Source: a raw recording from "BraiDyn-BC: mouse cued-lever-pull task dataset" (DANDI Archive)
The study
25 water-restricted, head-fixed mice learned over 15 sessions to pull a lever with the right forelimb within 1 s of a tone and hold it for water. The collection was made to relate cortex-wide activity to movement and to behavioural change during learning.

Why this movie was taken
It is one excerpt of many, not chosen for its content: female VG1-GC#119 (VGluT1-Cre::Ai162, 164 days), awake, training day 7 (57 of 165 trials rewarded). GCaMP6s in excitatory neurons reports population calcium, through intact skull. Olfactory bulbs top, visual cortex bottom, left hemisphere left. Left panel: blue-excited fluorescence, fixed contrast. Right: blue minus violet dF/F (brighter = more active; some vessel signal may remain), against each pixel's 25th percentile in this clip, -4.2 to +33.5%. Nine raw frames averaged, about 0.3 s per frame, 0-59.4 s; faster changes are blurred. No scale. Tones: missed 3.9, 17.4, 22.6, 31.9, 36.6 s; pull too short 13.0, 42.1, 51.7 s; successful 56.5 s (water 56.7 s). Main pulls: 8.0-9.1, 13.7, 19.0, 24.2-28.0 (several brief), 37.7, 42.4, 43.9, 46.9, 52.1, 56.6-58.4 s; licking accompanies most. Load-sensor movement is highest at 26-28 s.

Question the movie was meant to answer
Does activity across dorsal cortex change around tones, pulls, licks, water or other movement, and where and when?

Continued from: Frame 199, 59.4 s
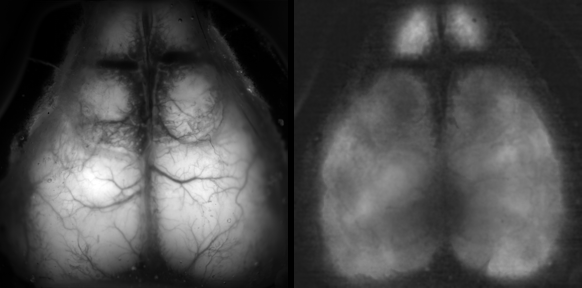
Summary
Excitatory neurons in each dorsal cortical area share drive through thalamic loops, local connections and the corpus callosum, and GCaMP6s reports their pooled calcium slowly. Over this minute the cortex alternated between quiet periods and broad bilateral surges. Surges accompanied most pulls (8.1, 13.8, 19.2, 24.3, 37.8, 42.6, 47.1, 52.2 and 56.7 s), were usually strongest in limb and trunk somatosensory cortex, and typically collapsed within about 2 s of the action. The activity at 0.0 s also belongs to a pull and licks; rises at 30.3 and 34.5 s came without a pull. Repeated pulls kept activity high from 24.3 to 28.8 s, and after the rewarded pull it peaked at 58.8 s, just after release. Frontal cortex usually faded first, then limb areas, then posterior cortex, probably as motor drive ended before body feedback. The olfactory bulbs tended to follow limb cortex by about 1 s. Vessels brightened at many pull onsets without a sideways brain shift, so early surges may be partly vascular.

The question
Partly. Activity clearly changes around pulls: limb, sensorimotor and often visual cortex rise bilaterally, and remain strong after vessels darken (14.4, 19.8, 38.4, 43.5, 47.4, 52.8 s). Pull and lick are partly separable: a large surge began at 24.2 s with no lick until 25.2 s, licks alone accompanied a smaller rise at 29.9-30.3 s, and the lick-free pull at 43.9 s added no second surge. Activity at 34.5 s with load-sensor movement but no pull or lick, and the forward-lateral peak during strong movement at 27.9 s, suggest that body movement or arousal contributes throughout. Tone responses are not established: frontal rises followed some tones (18.0, 22.8 s) but also preceded tones or occurred apart from them (7.5, 22.2, 35.7 s). Water came once, during a long pull, so 56.7-59.4 s cannot isolate reward. Differences across learning cannot be judged from one clip.

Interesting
1. Frontolateral motor cortex rose 0.5-0.8 s before some pulls: strongly at 7.5 and 46.2 s, moderately at 55.8 s, barely at 51.3 s, the last three with limb cortex suppressed. This could be preparation, with the rewarded pull already planned before its tone. Low to moderate confidence: the 13.7 s pull had no such rise, and an equally strong one at 35.7 s led to no pull for 2 s. In another mouse's clip frontal cortex also tended to rise first; in this mouse on day 15 only the limb dip was consistent on average. Align many trials to pull onset with body video, then silence frontal cortex optogenetically in that window.

2. The olfactory bulbs rose late after actions, rewarded or not (10.5, 15.3, 44.1, 48.3, 59.4 s), and had usually sunk back to or below reference before the next pull. Sniffing might follow actions. The lag is moderately secure and also appears in the day 15 clip; the cause is a guess. Record breathing, and test with nostril occlusion or odour-free air.

3. Visual cortex differed between hemispheres: left above right by up to 16% at 24.3-26.7 s, then right above left by 11% at 48.6 s. This could mean unequal visual input or independent local drive. Moderate confidence that the difference is real, since it is large, sustained and reverses; the cause is open. Track both eyes, repeat in darkness, and compare with a calcium-insensitive GFP control.

